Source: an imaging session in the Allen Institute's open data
# Same stripes, different cells: slow takeovers in the visual cortex of a running mouse

A mouse runs, and its running drives a pattern of stripes across a screen. One set of neurons in its visual cortex responds to the flow. Then, over ten or twenty seconds, those neurons fall nearly silent and a different set takes over. The mouse is running at its usual speed and the stripes are moving as before. Within a minute the takeover is finished.

This happened four times in 26 minutes, with largely the same cells each time, in two visual areas together. It is the most unexpected thing in a session designed to ask something else: how cortex responds when the visual consequences of running are briefly violated.

## The circuit and the experiment

Primary visual cortex (V1) and its neighbour, the lateromedial area (LM), combine input from the eyes with signals about movement and arousal. One theory holds that they use movement to predict visual flow and then report the error. It draws on neurons that fire when flow halts while a mouse keeps running (Keller and colleagues, 2012). A rival account says that such neurons simply prefer slow or still patterns, and that running amplifies them (Muzzu and Saleem, 2021).

Here 1,730 neurons were imaged for 72 minutes in a three-month-old male mouse. Excitatory and inhibitory cells both carried a calcium indicator, concentrated in the cell body, and cannot be told apart by their label. Each area was sampled at four depths. These lay near 70 µm (layer 1, whose sparse neurons are inhibitory), 190 µm (layer 2/3), 300 µm (around the top of layer 4) and 400 µm (layer 4 or upper layer 5). Layers are inferred from depth. Activity is given as ΔF/F, the fractional rise in a cell's fluorescence.

For 26 minutes, vertical stripes were coupled to the wheel. They were occasionally halted, blanked or rotated for 0.35 seconds. Later, during playback, the stripes moved independently of the mouse. Flashed gratings came before and after the coupled period, and a noise movie and a mapping stimulus came last.

The mouse was a keen runner. It ran two thirds of the time, typically at 45 cm/s, and drove the stripes at about 6 cycles per second. Playback was slower, at 2.4 cycles per second, which matters for every comparison between the two.

## 1. Two groups of neurons trade places for tens of seconds

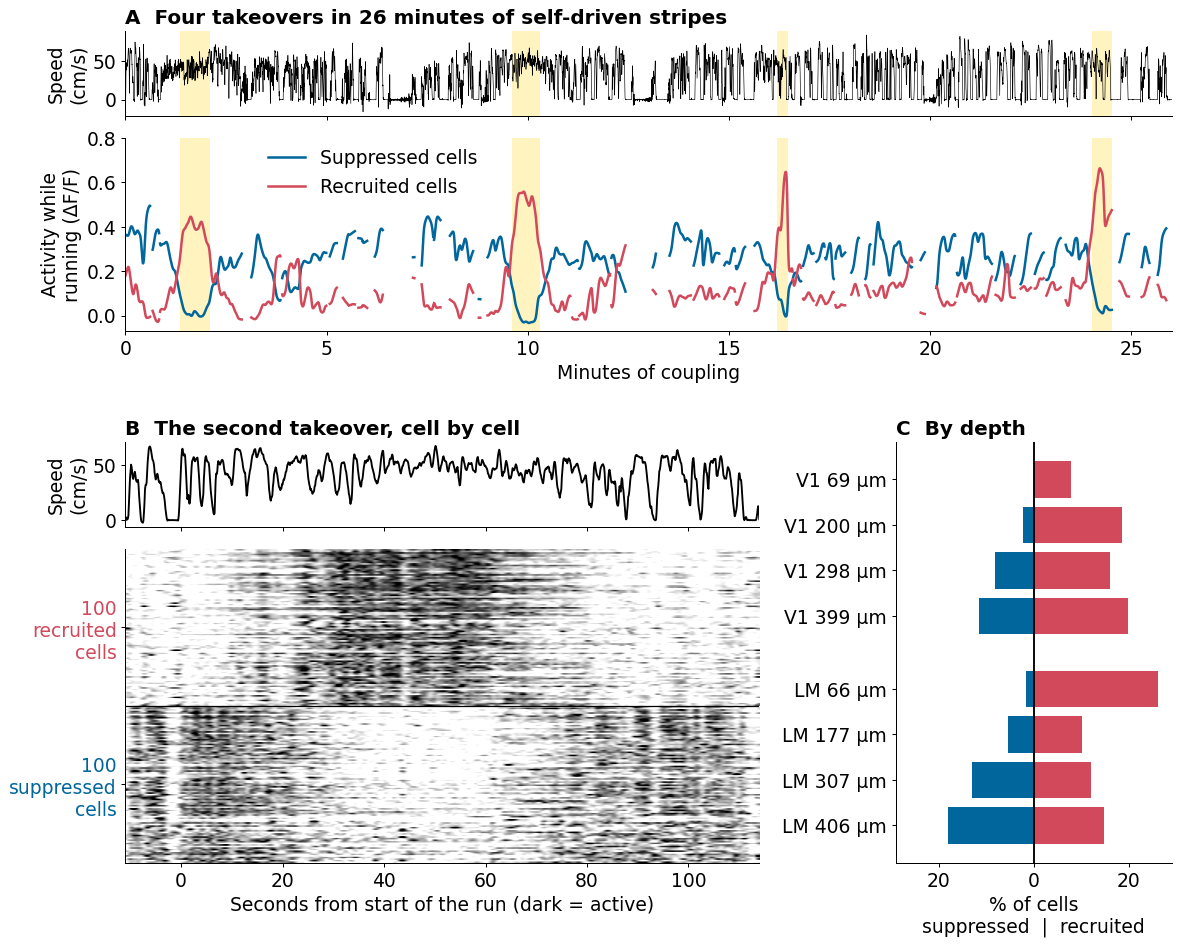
The four takeovers lasted 46, 43, 16 and 30 seconds and began about 7 to 8 minutes apart (A). A few weaker, partial ones fell between them. In the four full episodes, 261 neurons (15%) were consistently recruited and 150 (9%) were consistently suppressed. Random stretches of ordinary running produced fewer than 50 such cells in total.

The membership was stable. The 100 most strongly recruited cells of any three episodes rose fivefold in the remaining one, on average from 0.09 to 0.45 ΔF/F. The 100 most suppressed fell from 0.28 to 0.04. Across all neurons, the pattern of change correlated at 0.74 to 0.85 between episodes, even those more than 20 minutes apart. Overall activity rose by only 16%, so the main change was in which cells were active.

V1 and LM moved together. Once running speed was allowed for, the takeover was the dominant slow fluctuation in each area, and its time courses in the two correlated at 0.93. The two groups were intermingled, with little clustering.

The balance shifted with depth (C). In the upper two planes, recruited cells outnumbered suppressed ones by 100 to 23, and mean activity in V1 layer 2/3 doubled. In the lower two planes the count was 161 to 127, and mean activity in deep LM fell by a fifth to a quarter.

The first two takeovers arose 29 and 24 seconds into the two longest runs of the coupled period. Both faded while the mouse was still running (B, with cells chosen from the other three episodes). The last two also arose in unusually long runs and ended when the mouse stopped. Neither group consistently changed first. Sustained running therefore seems to favour the state, but simple fatigue of the first group would not explain why that group recovers in mid-run.

## 2. The takeover changes which cells carry the flow, and spares brief responses

The recruited cells were responding to the screen. During takeovers about half of them detectably followed the passing stripes cycle by cycle. Of the neurons that preferred the stripes' forward direction, 40% were recruited, against 14% of neurons tuned to other directions. Both groups nevertheless held cells of every preference.

Vision otherwise went on much as usual. Five sudden 90° rotations happened to fall inside takeovers. The cells most responsive to that event gave 0.72 ΔF/F, the same as at other times. Stripe-tracking cells outside the two groups kept their rhythmic response and its timing. A closed eye or a blocked view would not spare these responses.

The other obvious explanations also fall short:

- **Speed.** The mouse averaged 46 cm/s inside takeovers and 47 outside. The logged stripe motion and mean eye position were the same.
- **Arousal.** The pupil was 3 to 10% larger in area during takeovers. But in ordinary running with an equally large pupil, the recruited cells reached only 0.13 ΔF/F and the suppressed cells stayed at 0.27.
- **Tissue movement.** Fluorescence around the cells changed by about 1%. Fast, spike-like transients grew three- to fivefold in one group and fell to about a quarter in the other.

Recent running, pupil size and eye position together predicted about a fifth of the state's variation. Nothing comparable appeared outside the coupled period, though no other stimulus offered such fast, sustained flow.

The cause is unknown. My guess is that a slow signal shared by both areas, perhaps a neuromodulator, loosens the inhibition that a large uniform pattern normally imposes on the upper layers. An unmeasured change of posture, something entering the edge of the visual field or an unlogged change in the display remains possible. The onsets were curiously evenly spaced in distance run, 115 to 124 metres apart, although a display fault tied to distance should not be reset when the mouse stops.

## 3. When the mouse stops, cells hold the position of the stripes

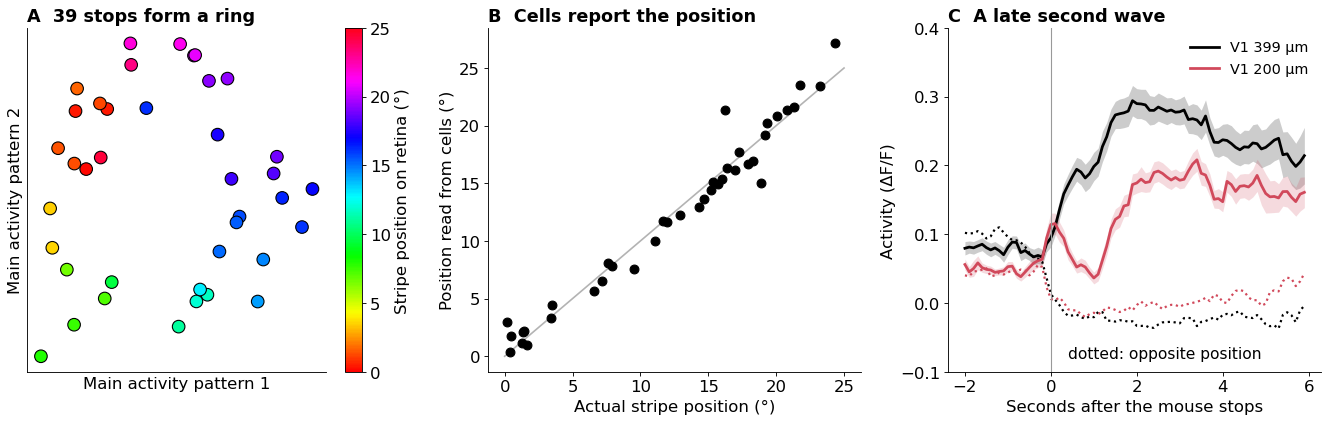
Whenever the mouse stopped during coupling, the stripes stopped too, at an arbitrary position. Each stop lit up its own set of neurons. Across 39 stops of at least three seconds, the population's activity patterns formed a ring, with one turn for each 25° period of the stripes (A).

In all, 491 neurons (28%) were tuned to where the stripes had landed, against 1% expected by chance. They made up 39% of V1 and 18% of LM, and reached 59% in the deepest V1 plane. Layer 1, where many cells were dim, had only about 6%.

The population reported the stripes' position on the screen to within a median of 1.6°, on stops not used to learn the code. Chance was 6°. Allowing for where the eye was pointing halved the error, to 0.75° (B). The code is therefore anchored to the retina.

This is the expected behaviour of simple cells, whose receptive fields have separate regions for light and dark. The smaller share in LM fits a stage that pools over position. Because the tuned cells came from one small patch of each area, the result also shows how completely a local group covers the possible positions.

## 4. In V1, the response to still stripes grows a second after the stop

An unchanging image might be expected to evoke a response that fades. Here it grew (C). The gap between cells at their preferred position and cells at the opposite position was 0.15 ΔF/F in the first second and 0.26 in the third. It widened in 35 of 39 stops. In the longest stops it was still 0.18 in the sixth second. The indicator's sluggishness inflates this rise. In inferred spiking, the gap grew by about 60% in V1 and not at all in LM.

V1 layer 2/3 showed two distinct waves, in inferred spiking as well as fluorescence. Suitably tuned cells rose to 0.12 ΔF/F as the stripes came to rest and sank to 0.04 a second later. They then climbed to 0.18 by two seconds. Cells in the deepest V1 plane rose in two steps with almost no dip.

The pupil was shrinking during the second wave, which argues against rising arousal. The growth also appeared in 25 of the 27 stops in which both eye and stripes were nearly motionless. It was weak in cells picked for their early response, so much of the second wave probably comes from cells that join late.

A plausible mechanism is that moving stripes leave behind about a second of suppression, which then lifts. Layer 2/3 behaved similarly in the grey gaps between flashed gratings. Its activity reached a minimum half a second after a grating vanished and more than doubled over the next second. Other work has found V1 neurons whose gain rises over seconds under the control of interneurons (Heintz and colleagues, 2022). This session cannot separate recovery from visual motion from recovery from running itself.

## 5. Much of the response to a halt describes the frozen image

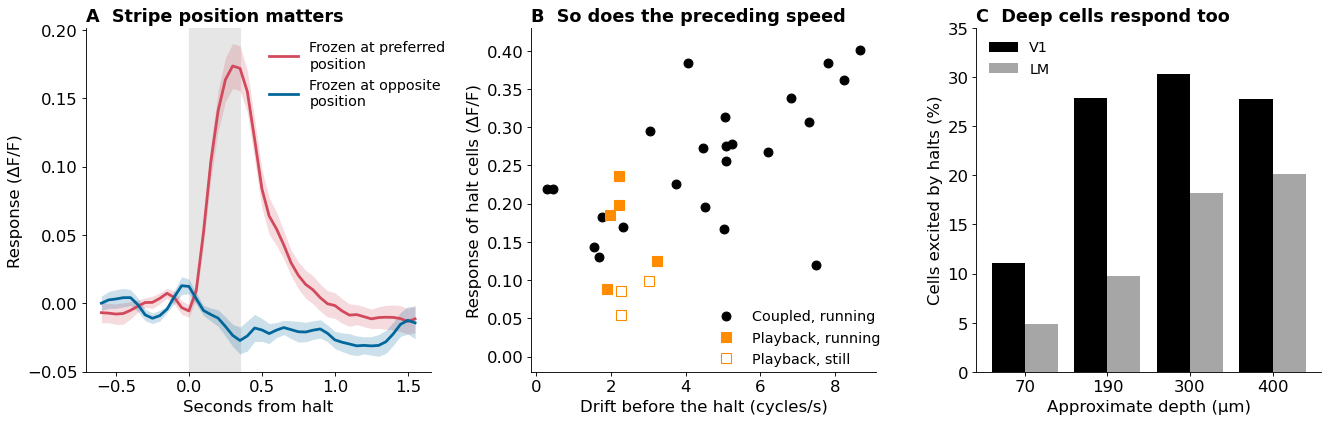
When the stripes halted while the mouse ran, 21% of neurons were excited and 8% were suppressed, compared with matched moments of uninterrupted running. The excited cells reached half their peak in 0.16 seconds, about 0.05 seconds later than cells responding to a rotation. In V1 they were equally common at all three depths below layer 1, at 28 to 30%. In LM they became more common with depth, from 10% to 20% (C). The superficial bias reported for mismatch neurons (Jordan and Keller, 2020) did not appear, but that study compared layer 2/3 with layers 5 and 6, mostly below these planes.

The voluntary stops reveal what many of these cells were signalling. A position-tuned neuron responded to a halt with 0.13 ΔF/F if the stripes froze at its preferred position. It gave −0.02 if they froze at the opposite one (A). The difference held in 22 of 23 halts. The code learned from voluntary stops located the frozen stripes in these imposed halts to within 1.3°. Half of all halt cells also responded to still stripes flashed from a grey screen, against 18% of other cells.

Position is not the whole story, since 56% of halt cells had no detectable tuning to it. These cells responded little at the moment of a voluntary stop, but then climbed to 0.13 within about two seconds. Many of them may also prefer still stripes.

The strongest halt cells gave twice the response in coupling that they gave in playback, 0.26 against 0.13. That looks like a prediction error, but the response also grew with the speed of the interrupted flow (B). Slow coupled halts gave 0.20, and playback halts during running gave 0.17. With only eight and five trials, those values are indistinguishable. There is still room for a motor contribution. Playback halts gave only 0.08 in the three trials when the mouse was still. Coupled responses followed running speed about as closely as the preceding flow (correlations of 0.6 to 0.7), and coupling ties the two together.

The other violations excited 20% of cells (blank), 24% (45° rotation) and 35% (90° rotation). Only 3.5% responded to all four. Each violation evoked its own pattern, correlating at just 0.15 to 0.31 with the others. The blank and rotation patterns recurred in playback, with correlations of 0.76 to 0.85. The halt pattern recurred less well, at about 0.5. The simplest reading is that visual tuning selects which cells respond and running scales the response. An additional error signal is possible, but this session does not establish one.

## 6. The effect of running on layer 1 of LM depends on the stimulus

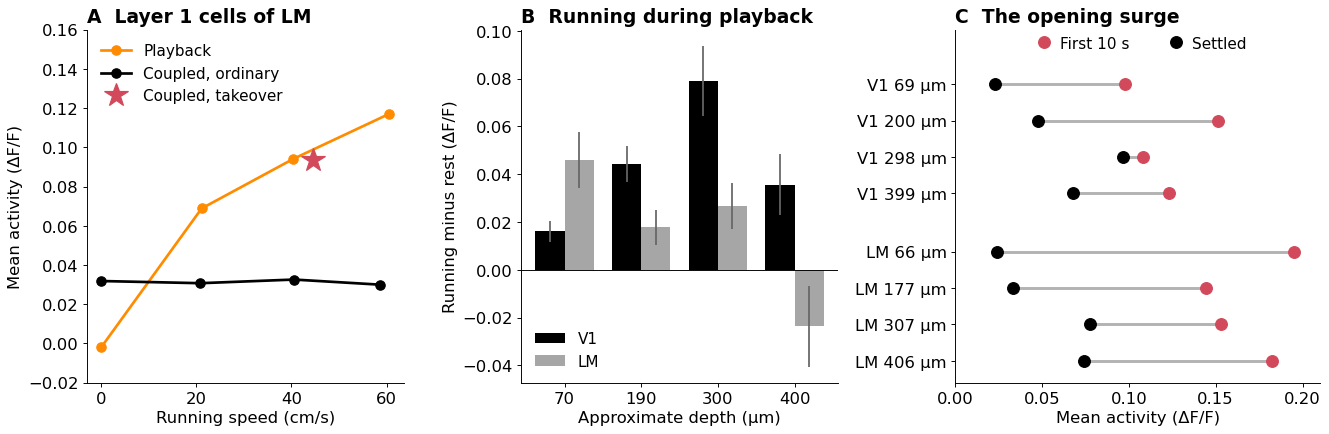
Labelling all neurons exposed the sparse cells of layer 1. More than half were dim, leaving 25 clear cells in LM and 26 in V1. These cells were poor halt detectors. Five of the 51 responded, against a quarter of comparably clear cells below, and their average response was zero.

The LM cells instead tracked the animal's state. During playback, running excited 20 of the 25 and suppressed two. Their activity climbed steadily from about zero at rest to 0.12 ΔF/F at top speed, whatever the stripes' speed (A). During ordinary coupled flow, their mean stayed near 0.03 at every running speed, because running now excited eight and suppressed twelve.

Takeovers lifted the group. Eleven of the 25 were recruited and none was suppressed. Their mean rose to 0.09, about what that running speed produced during playback.

Deeper cells also depended on context. During playback, running roughly tripled mean activity in the two middle planes of V1 (B). During coupling, V1 layer 2/3 was no more active in running than at rest. The deepest LM plane gained nothing from running even in playback, with 43% of its cells suppressed and 41% excited.

It is tempting to say that predicted flow cancels the running signal, and that a takeover is a lapse in that cancellation. This is a guess. Coupled flow was faster than playback, and the coupled stripes were still at rest, so visual tuning could produce the same flat line. Running also had little effect on the typical layer 1 cell when the screen was mostly grey. Other work shows that the effect of running on interneurons depends on visual context (Pakan and colleagues, 2016). In auditory cortex, layer 1 cells give prolonged inhibition to the upper dendrites of pyramidal neurons (Abs and colleagues, 2018). That offers one route by which their recruitment could quiet deep cells during a takeover.

## 7. Responses settle within a minute, then hold or grow

The session opened with a surge (C). Over the first ten seconds of gratings, every plane averaged 0.10 to 0.20 ΔF/F, and the upper planes then settled much lower than the deep ones. Layer 1 of LM began eight times as active as it later became, and layer 2/3 three to four times. V1 near 300 µm had settled within about two seconds. In the other seven planes the surge decayed with time constants of 4 to 15 seconds.

A similar surge came at the start of the movie nearly an hour later, so it is not just an effect of starting the microscope. The first 20 seconds evoked 1.6 to 3.3 times the activity of the same frames on their second showing, again most in layer 1. Running speed was similar, but the pupil was 27% larger. Arousal and recovery from adaptation probably both contribute. The cell patterns of these surges resembled the takeover only weakly (correlations of about 0.1 to 0.2), so a takeover is not simply a repeat of the response to something new.

Over longer times the cells did not tire. Halt responses were 0.24 ΔF/F in the first eight running trials and 0.27 in the last eight. After 26 minutes of one pattern, tuned neurons responded more strongly to their preferred flashed grating than before. The gain was 26% for cells that preferred directions near the coupled flow and 28% for the rest. The whole-population response, however, grew by only 21% for those directions and by 77% for the others, so a general gain may mask some adaptation to the stripes. The pupil enlarged by 22% over the same period, and arousal cannot be separated from experience as the source of that gain.

## What this session adds

In this mouse, responses to brief events were dependable. Cells reported where stripes had frozen, or how they had turned, and kept doing so for the whole coupled period. The response to steady, self-generated flow was far less fixed. Nearly a quarter of the neurons changed their part in it, repeatedly and together, on a timescale that averaging over trials would hide. Four episodes in one animal cannot show how general this is. They do show that the logged stimulus, running speed and pupil size were not enough to say which neurons would be active.

